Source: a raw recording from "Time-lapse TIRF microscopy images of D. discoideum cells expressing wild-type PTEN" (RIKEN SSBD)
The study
PTEN is a PI(3,4,5)P3 phosphatase that shuttles between cytoplasm and plasma membrane. The collection has one full field each of wild-type PTEN and seven mutants, PTEN1 to PTEN7, with progressively less positive charge in the c-alpha-2 helix of the C2 domain, plus one short close-up.

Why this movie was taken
It is the PTEN2 field of that series (number from the file name). PTEN2-Halo is labelled with tetramethylrhodamine (grey) and imaged by single-molecule TIRF at the glass-facing membrane of living Dictyostelium, starved 4 h with cAMP pulses in the last 3 h, under agarose. Small spots within a cell are labelled molecules at the membrane; loss of a spot can mean unbinding, blinking or bleaching. Spots outside cells are probably dye or debris. Single panel, 300 consecutive frames, 33 ms apart, 0.00 to 9.97 s. No stimulus, drug or gradient is recorded. Listed scale 0.033 µm per pixel, unverified and perhaps twofold too small. Frames are smoothed and background-subtracted, with fixed contrast and no bleaching correction; brightness cannot be compared between movies. The bright top band and dark left margin are probably artefacts.

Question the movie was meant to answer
Where do PTEN2 molecules appear on the glass-facing membrane, how long do they stay, and do they move?

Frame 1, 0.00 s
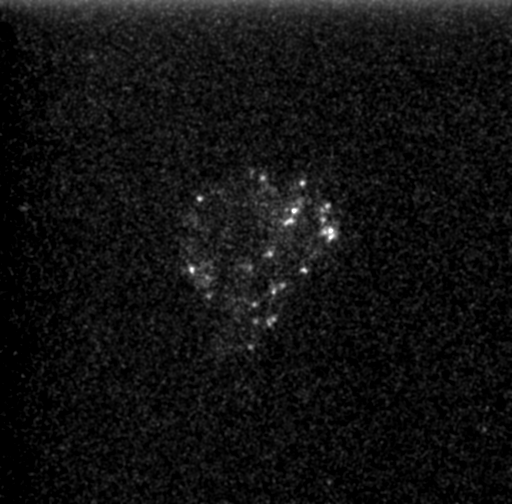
A starved *Dictyostelium* cell keeps its front and rear distinct partly through PTEN, which removes the 3-phosphate from PI(3,4,5)P3 to leave PI(4,5)P2. PTEN works only at the membrane and cycles on and off it from a cytoplasmic pool. In other work on polarised cells it is depleted at the PIP3-rich leading edge and enriched at the sides and rear. Positive residues on its C2 domain probably help hold it against acidic inner-leaflet lipids, so PTEN2, with some of that charge removed, tests how far this contact sets where molecules land, how long they stay and how they diffuse.

At this moment one cell has roughly twenty PTEN2-Halo spots on its glass-facing membrane, so the mutant can still bind. The molecules outline a roughly heart-shaped footprint, many near its periphery and fewer in the middle, with the densest group at one lateral edge, where several overlap. That group could be a local binding preference, chance, or membrane pressed closer to the glass. Faint haze between spots may be cytoplasmic or fast-moving PTEN2 that blurs within an exposure. Elongated spots could be neighbours or molecules moving during the exposure. A single frame gives neither lifetime nor mobility, and nothing yet identifies the cell's front.

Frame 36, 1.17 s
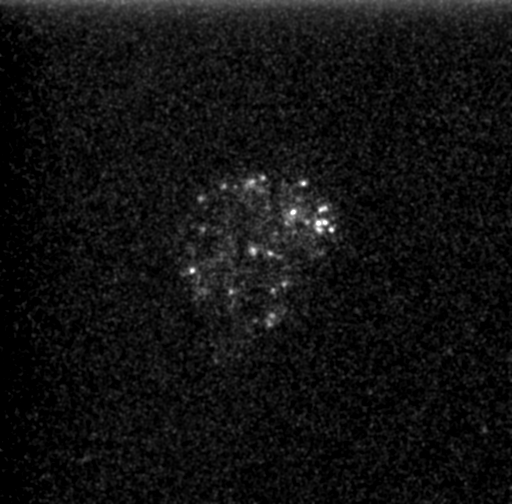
PTEN2 is turning over on the membrane with at least two behaviours. Several molecules hold almost the same position for the whole 1.17 s: one at the edge opposite the dense group, one just inside that group, and others along the upper margin and lower flank. Other spots are brief: one on the flank below the dense group is gone by 0.40 s, one in the upper interior lands by 0.23 s and is lost before 0.60 s, another beside it lasts only from about 0.50 to 0.67 s, and a further one is new near the centre at 1.17 s.

The short stays fit weak, reversible lipid binding. Blinking can also end spots; bleaching is probably too slow to explain most of these losses, since immobilised PTEN-Halo in fixed cells bleached at about 0.1 per second in other work [PMC3542079]. The stationary ones probably have an extra hold, such as a protein partner or confined membrane; repeated binding at one site or dye stuck to the glass could look similar. The dense lateral group persists while its members rearrange, making a one-frame coincidence less likely. Haze between spots still suggests a faster pool. The footprint barely changes, so front and rear remain unassigned.

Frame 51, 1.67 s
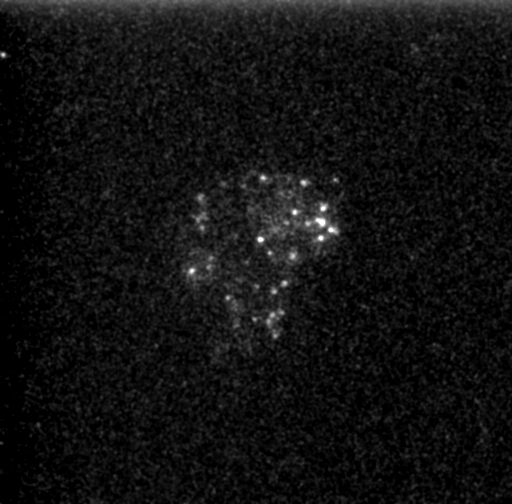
PTEN2 keeps exchanging on a membrane whose footprint barely changes, and newly landed molecules show both kinds of stay. One molecule appears on the lower side of the dense lateral group by 1.40 s, another in the nearby interior by about 1.30 s, and a third, bright and deeper in the interior, by 1.63 s; all three remain at 1.67 s. A molecule at the narrow lower tip is seen only at 1.50 s, and the central one present at 1.17 s is gone by 1.27 s. So reduced C2 charge still permits new stays of at least a quarter of a second, alongside much shorter ones.

The bright molecule just inside the dense group dims between 1.50 and 1.60 s without moving, as if two unresolved labels became one, though blinking or slight axial movement could do the same. On the flank below the opposite edge, a second molecule lands beside an existing one by 1.27 s; the first then ends by 1.60 s while the second stays. Neither drifts, so this is independent landing and loss, not diffusion. A spot outside the cell also holds still from 1.40 s, so immobility alone does not prove PTEN2 binding.

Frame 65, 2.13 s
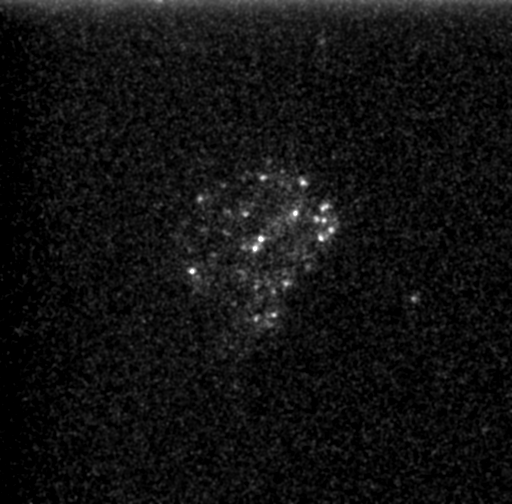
PTEN2 continues to swap at scattered sites while some molecules stay anchored. In the interior, one molecule holds its place throughout; a second settles beside it by 1.90 s and remains bright and still to 2.13 s. Two nearby molecules, fixed until 1.83 s, are both lost around 1.90 s; one of them had held its central site since 0.00 s. One could have hopped to the newly occupied site, but neither drifts that way beforehand, so separate loss and landing is the simpler reading. Long stays are thus not confined to the periphery.

The dense lateral group again outlasts its members: its brightest overlapping spot gives way to dimmer, resolved ones by 1.83 s, and an inner member seen through 2.07 s is lost by 2.13 s. That favours a lasting local preference or closer glass contact over one aggregate. The still spot outside the cell, present since 1.40 s, vanishes between 1.97 and 2.07 s. Dye can therefore detach, blink or bleach on this timescale, and this spot cannot say which. In other work immobilised PTEN-Halo bleached only about once in ten seconds [PMC3542079], so bleaching probably explains a minority of the losses here.

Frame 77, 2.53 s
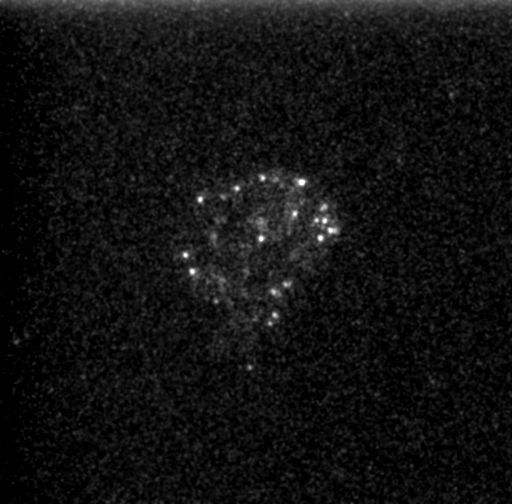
PTEN2 is now held mostly around the rim of the contact membrane, through a few new landings on top of a stable set. A molecule lands on the upper margin by 2.40 s and stays in place to 2.53 s. Beside the long-lived one opposite the dense group, a faint signal from 2.40 s becomes a bright spot by 2.53 s. In the interior, one of the adjacent pair is lost by 2.20 s while its partner stays, so two neighbouring molecules end independently.

The dense group changes less than before: most members keep their positions, and one appears on its outer side by 2.33 s. Holding this still for 0.4 s suggests anchoring or confinement rather than free lipid diffusion, and the reduced C2 charge has not abolished it. The rim bias could reflect local lipids or partners, but closer glass contact or chance remain possible. Interior haze persists, consistent with a mobile pool. A fixed spot outside the cell also lasts until 2.40 s, so stationary dye remains an alternative for individual spots.

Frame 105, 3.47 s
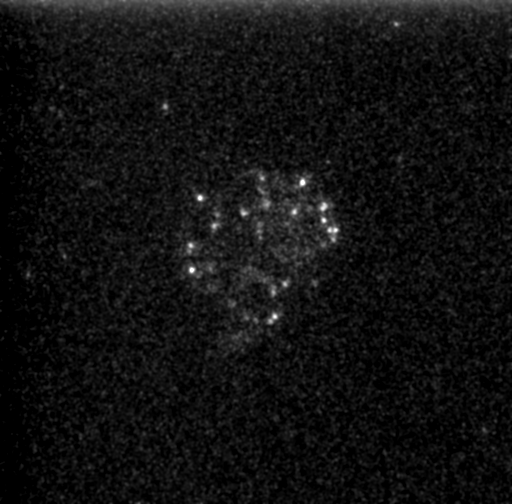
PTEN2 keeps being released and replaced around the contact rim, and one rim molecule appears to move slowly while others end without drifting. The molecule that landed on the upper margin by 2.40 s is last seen at 3.13 s, a stay of about 0.75 s. The bright interior one holds its site to 3.43 s, about 1.8 s after it landed, and is gone by 3.47 s. Ending in place fits unbinding, blinking or bleaching better than escape by diffusion.

The spot that had just brightened at the edge opposite the dense group does not stay put. It steps outward by 2.67 s, then shifts along the edge toward its long-lived neighbour, flickering at 2.83 s, and is lost after about 3.2 s; the shifts total roughly a third of a micrometre at the listed scale. Slow lateral diffusion fits, though successive nearby landings are possible. A separate molecule lands just above by 2.90 s and keeps its site to 3.47 s. The highest anchor on that rim becomes clearly brighter in place by 2.70 s, as if a second label joined it.

The dense group loses its inner members by 3.00 s, leaving a row along the cell edge. Soft interior spots, new at 3.47 s, may belong to the mobile pool, and both lower-flank pairs barely move.

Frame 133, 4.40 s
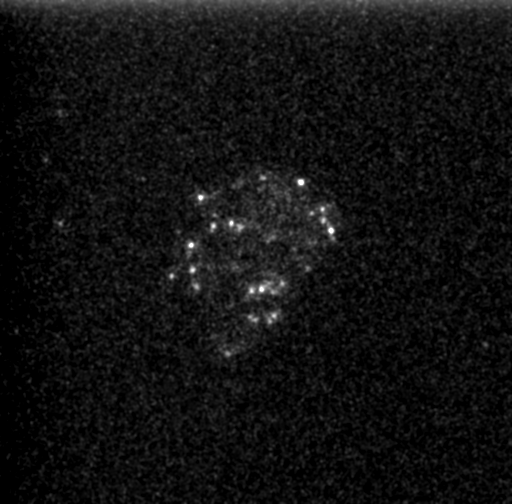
PTEN2 is building up along the lower flank while anchored molecules elsewhere hold their places. The lower pair gains molecules on its inner side by 3.93 s, and the upper pair becomes a short row by 4.23 s, with two bright members still present at 4.40 s. Since the footprint hardly changes, the flank probably offers more favourable binding at these sites, through lipids or partners, though closer glass contact or chance clustering could do the same.

One of the oldest stays ends here: the molecule just inside the dense group, at its site since 0.00 s, vanishes in a single step between 3.77 and 3.80 s without drifting, after unbinding or dye loss. The rim molecules opposite the dense group and at the upper margin stay put, and one interior molecule remains fixed for the full 0.93 s, so reduced C2 charge still permits prolonged, nearly immobile stays. The soft central spots from 3.47 s are gone by 3.63 s, consistent with brief or mobile PTEN2. The dense group keeps its edge row and regains an inner member by 4.10 s. Single spots at the narrow tip and just outside the opposite edge at 4.40 s are too new to interpret.

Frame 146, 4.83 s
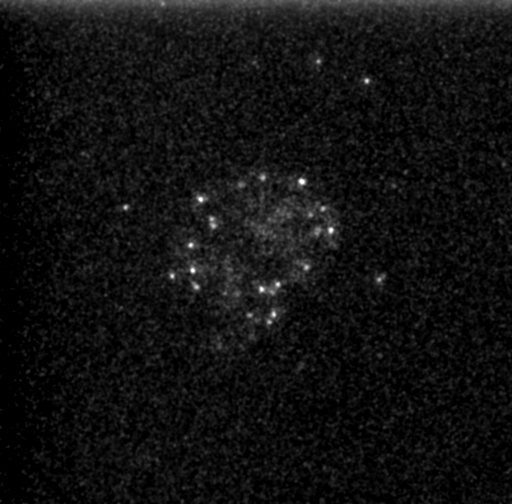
PTEN2's build-up on the lower flank proves transient: the upper cluster spreads into a row of molecules along the membrane by 4.47-4.53 s, then thins by 4.73 s to three fixed molecules, the older pair and a bright inner one that landed around 4.20 s. With an almost unchanged footprint, this points to landing and loss at a favoured strip rather than a growing assembly, although bleaching and blinking add to the losses.

At the narrow tip, the molecule first seen at 4.40 s stays bright to 4.60 s and is gone by 4.63 s. By contrast, the one just outside the opposite edge flickers but keeps its place throughout, as do its rim neighbours. One fixed interior molecule is lost by 4.83 s while another remains.

Soft, elongated signals appear in the interior at 4.70-4.77 s without lasting as fixed spots, probably PTEN2 moving during the exposure. The dense group loses a middle member by 4.60 s, its site having been filled since 0.00 s, but keeps its brightest edge molecule.

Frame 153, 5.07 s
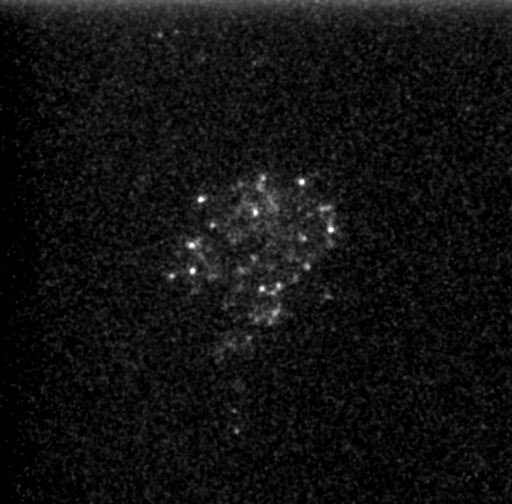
PTEN2 shows its two kinds of membrane behaviour side by side: anchored molecules around the rim and faster, blurred ones inside. The brightest dense-group edge molecule, the upper-margin ones and most of the opposite rim keep their places for the full 0.23 s. Just beneath the upper margin, a soft patch appears by 4.93 s, changes shape from frame to frame and is drawn out into short streaks by 5.07 s. This probably reflects several molecules diffusing during each exposure, though a brief change in glass contact could contribute.

Sharp signals in this region lie at different sites at 4.93, 5.00 and 5.07 s; the first is a site that has flickered since about 4.67 s. Their separation is large for one molecule that stays sharp within an exposure, so separate brief landings are likelier.

On the lower flank, the three molecules of the upper cluster simply hold their sites, while the lower cluster blurs by 5.07 s. One molecule low on the opposite rim ends in place by 5.00 s. Signal at the tip flickers and does not establish protrusion.

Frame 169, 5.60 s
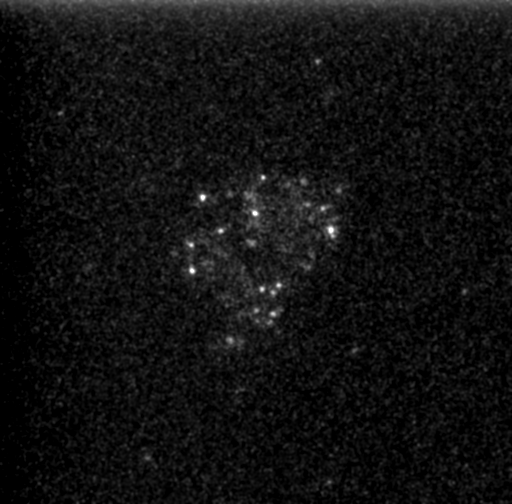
PTEN2 renews its membrane population by independent landings and losses, and one apparent movement is really a handover. Between the upper margin and the edge opposite the dense group, one molecule stays nearly fixed to 5.50 s, ending a stay of about 2 s. A second joins it by 5.44 s, and only the second remains at 5.60 s. Their coexistence argues against one molecule hopping and suggests a shared binding patch, or chance.

The dense group's edge molecule brightens by 5.44 s and has a lower shoulder at 5.60 s, as if another PTEN2 landed within the optical resolution. In the interior, one molecule holds throughout, while another nearby is seen only from 5.10 to 5.23 s. The outermost opposite-edge molecule fades by 5.34 s. On the upper margin, a bright signal present since 0.00 s dims and is nearly gone by 5.60 s, so even one of the longest holds ends in place.

The upper flank trio stays anchored. Changing haze on the dense-group side still fits mobile PTEN2, and a soft spot at the tip is too new to interpret.

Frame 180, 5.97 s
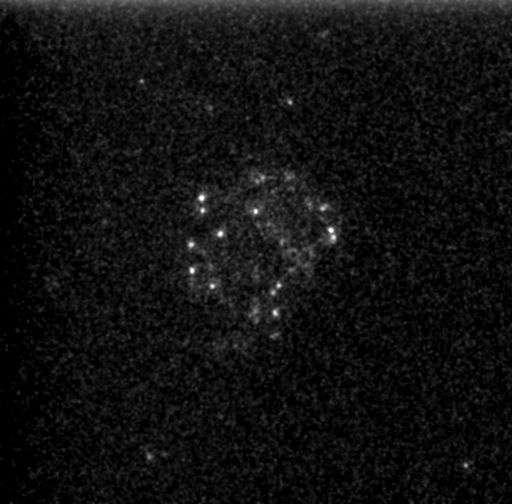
PTEN2 is filling the rim opposite the dense group while the anchored molecules there stay put. One molecule settles low on that rim by 5.70 s and holds its site to 5.97 s; a soft, drawn-out signal lay close to that spot at 5.67 s, so a mobile PTEN2 may have been captured there, although a blurred neighbour followed by a fresh landing would look the same. Higher up, a weak companion to the long-lived molecule appears at 5.67 s and is clearly resolved by 5.97 s.

The lower shoulder on the dense group's edge molecule separates into a distinct spot by 5.97 s, supporting the second molecule inferred earlier. Meanwhile the flank trio loses its innermost member in place after 5.90 s, following a stay of about 1.7 s, and the soft tip spot is gone by 5.67 s. The interior anchor persists amid shifting haze, so slow and fast pools still coexist. Bright spots outside the cell at 5.67 and 5.90 s show dye also touches glass briefly.

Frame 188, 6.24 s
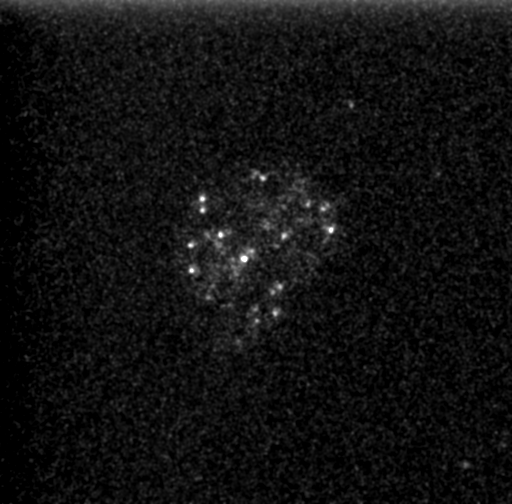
PTEN2 exchanges anchored molecules in the interior while the contact footprint stays put. A molecule in the half nearer the dense group lands by 6.00 s and holds its site to 6.24 s, while an upper interior one, sharp at 6.00 s, is lost in place by 6.07 s. Both are visible at 6.00 s, so this is separate landing and loss rather than a hop. A third lands near the centre by 6.20 s and is brighter at 6.24 s with a weak companion, perhaps from a second label arriving close by.

The mobile pool shifts too. A diffuse band spans the upper interior at 6.00-6.07 s, then haze strengthens toward the opposite rim, probably from PTEN2 moving within each exposure, though changing glass contact could contribute.

The second molecule at the dense group's edge dims by 6.10 s and is gone by 6.14 s while its partner remains, and an inner one low on the opposite rim ends after 6.20 s. Neighbours thus turn over individually, through unbinding or dye loss.

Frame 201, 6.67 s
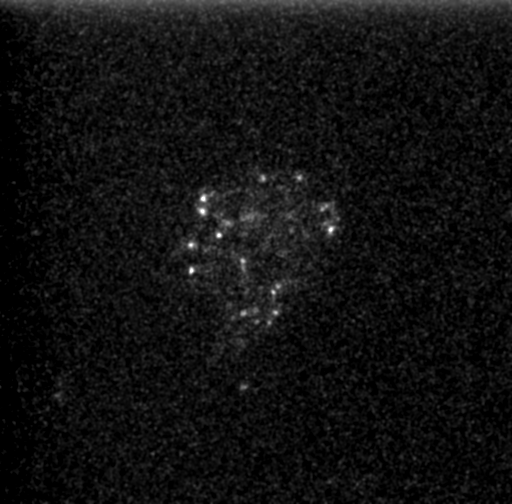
PTEN2 swaps short-lived interior molecules while most rim anchors hold, so by 6.67 s the sharp spots again lie mainly around the edge of the contact. The bright central signal drops sharply by 6.30 s, yet a weaker spot flickers at nearly the same site to 6.60 s. This fits loss of one of two overlapping labels, though blinking could also do it. By 6.67 s that spot is drawn out, perhaps because the remaining molecule has begun to move or a mobile neighbour blurs into it. The interior molecule nearer the dense group ends in place after 6.37 s, a stay of roughly 0.4 s.

New molecules land by 6.37 s on the upper margin and lower flank, and both hold to 6.67 s. Beside the dense group's edge molecule, another is resolved from 6.37 to 6.54 s, close to where an earlier one was lost. Such re-use favours a local binding preference, although blinking of one label remains possible. Haze near the opposite rim shifts and fades after 6.37 s, consistent with mobile PTEN2.

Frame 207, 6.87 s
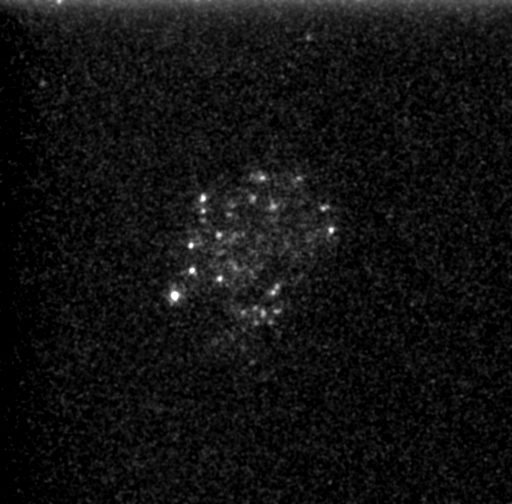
PTEN2 keeps its rim anchors while mobile molecules gather in the lower interior, and an unusually bright signal arrives just beyond the rim opposite the dense group. That signal appears at 6.84 s and by 6.87 s far outshines any nearby molecule. Arrival partway through an exposure could explain the dimmer first frame, but its final brightness suggests several labels together. As it lies just outside the previous footprint, dye or an aggregate is at least as likely as PTEN2 binding, and it does not establish protrusion.

The central molecule, drawn out at 6.67 s, is compact at the same site by 6.70 s, dims at 6.77 s, returns at 6.80 s and is lost by 6.87 s. This favours blinking or a passing neighbour over the earlier idea that it had begun to move.

Soft interior patches shift between frames, and a sharper spot at 6.87 s may be a slowed PTEN2 or a new landing. The lower flank cluster becomes a short row by 6.77 s, again supporting repeated binding there.

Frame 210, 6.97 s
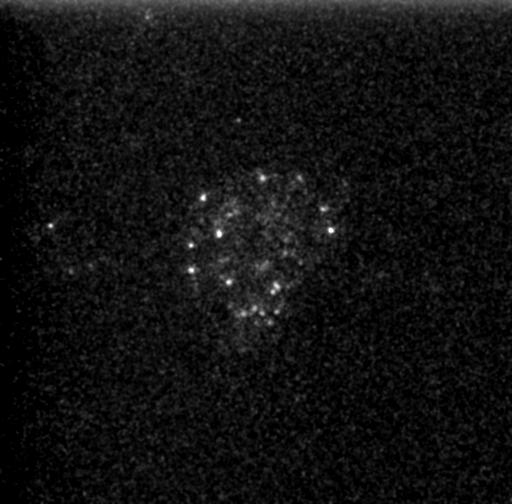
PTEN2 keeps its anchored rim population while molecules on and near the rim opposite the dense group turn over one by one. The very bright signal just outside that rim dims by 6.90 s and is gone by 6.94 s, after only about 0.1 s. Its stepwise fall and lack of any surrounding membrane signal fit a passing dye particle or aggregate better than a single bound PTEN2, and give no sign of protrusion.

High on that rim, the weak companion of a long-lived molecule fades by 6.94 s and is lost by 6.97 s without drifting, while its partner stays. Just inside, another molecule brightens and elongates by 6.94 s at the same site, probably as a second PTEN2 lands unresolved beside it.

The sharp molecule new at 6.87 s is displaced once, between 6.90 and 6.94 s, then holds its new site. This may be a hop between brief holds, or loss and a nearby landing. Two upper-interior molecules are gone by 6.94 s, while the lower-flank row persists.

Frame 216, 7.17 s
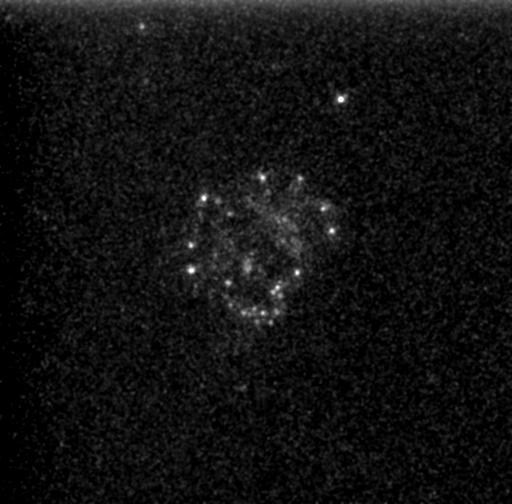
PTEN2 keeps its rim anchors while its mobile pool spreads through the half of the contact nearer the dense group. A drawn-out signal runs inward from an upper-margin molecule at 7.07 s, blurs at 7.14 s, then leaves a compact spot at the original site by 7.17 s. A fast PTEN2 probably passed or briefly stopped beside an anchored one. Haze below it shifts each frame and forms a diagonal band by 7.17 s, consistent with diffusion within exposures, though changing glass contact could contribute.

Just inside the opposite rim, the molecule I read as joined by a second dims at 7.00 s, brightens at 7.07 s and is gone at 7.10 s. Total loss in one frame makes one fluctuating label at least as likely as two molecules.

Near the highest anchor on that rim, a molecule is sharp only at 7.14 s. The lower-flank cluster swells around 7.10 s, then thins. A new spot between it and the dense group at 7.17 s is too recent to interpret. An immobile bright spot outside the cell from 7.04 s is probably dye.

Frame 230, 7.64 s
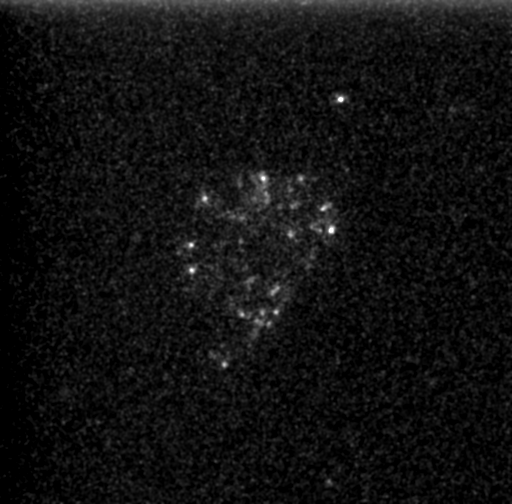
PTEN2 keeps its rim anchors for another half second while a brief, bright binding event comes and goes in the lower interior. Only soft haze lies there at 7.34 s; a bright, slightly elongated signal appears by 7.40 s, shifts a little by 7.47 s and is gone by 7.57 s. Several molecules briefly sharing a site, or a small labelled aggregate, would explain the brightness. The molecule just below it holds its place from 7.24 to 7.57 s, so a momentary change in glass contact is unlikely.

The spot between the lower-flank cluster and the dense group proves short-lived, fixed through 7.34 s and lost by 7.40 s. The dense group's edge molecule brightens from 7.40 s, perhaps with a second label, and the one above it splits into a close pair by 7.64 s.

Mobile haze moves from a patch beneath the upper margin into scattered streaks. At 7.64 s a faint trail runs from the flank cluster toward a single new spot at the very end of the narrow tip. Weak haze has reached nearly this far since the start, so the spot probably marks PTEN2 on an existing lobe of membrane, or dye just beyond it, rather than a new extension.

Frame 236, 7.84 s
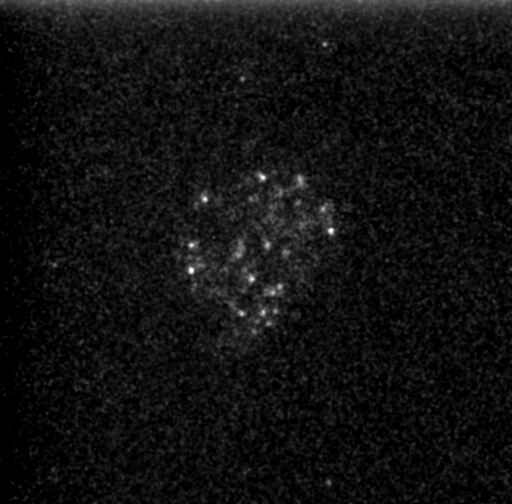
PTEN2 keeps its rim anchors while its mobile pool again fills the interior. Haze gathers beneath the upper margin at 7.77 s, then breaks into soft patches across the half nearer the dense group by 7.84 s, consistent with diffusion within exposures. The lower-interior molecule that has sat just below the recent bright event since about 7.2 s stays at its site, blurs at 7.80 s and is sharp again at 7.84 s, so a mobile neighbour or blinking probably disturbed its signal rather than any real movement. Just below the dense group's edge molecule, another is seen only from 7.70 to 7.77 s, a short stay beside one that persists.

The single molecule at the end of the tip stays fixed, fades after 7.67 s and is gone by 7.77 s. The faint haze of the narrow lobe runs from the flank row to about this point, as it has throughout, so nothing here indicates protrusion. The bright outside spot, fixed since 7.04 s, drops out between 7.74 and 7.77 s, showing again that probable dye can mimic an anchored molecule for 0.7 s.

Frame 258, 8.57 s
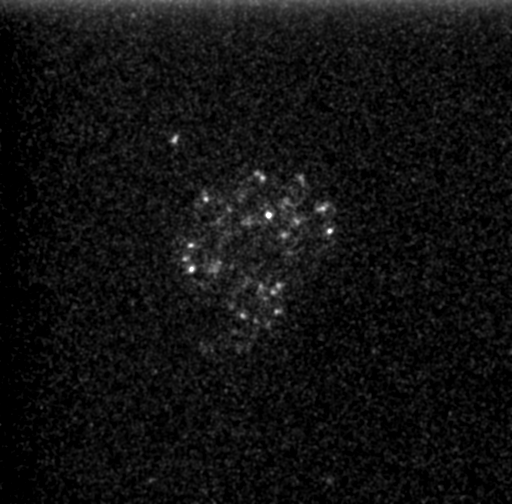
PTEN2 now takes up lasting positions inside the contact membrane as well as at its rim. A very bright molecule lands below the upper margin at about 8.27 s and stays virtually motionless to 8.57 s. Its early extra brightness fits two unresolved labels, though a single fluctuating label is possible. Toward the dense group, one molecule is sharp at 8.07 s, weaker later, but at the same site to 8.57 s, and another lands by 8.23 s and also holds. So anchoring is not just a property of the cell edge, although the rim still holds the most persistent molecules.

Two other interior stays end in place: one from 8.07 s is lost by 8.44 s, and the lower-interior molecule, at its site since about 7.2 s, is last seen at 8.53 s and gone by 8.57 s, after some 1.3 s. That supports the earlier reading that it was disturbed, not moving.

A third molecule appears between the two opposite-rim anchors by 8.57 s, beside soft signal that may be mobile PTEN2. The tip molecule at 7.97 s is gone by 8.07 s, and scattered outside spots are probably dye.

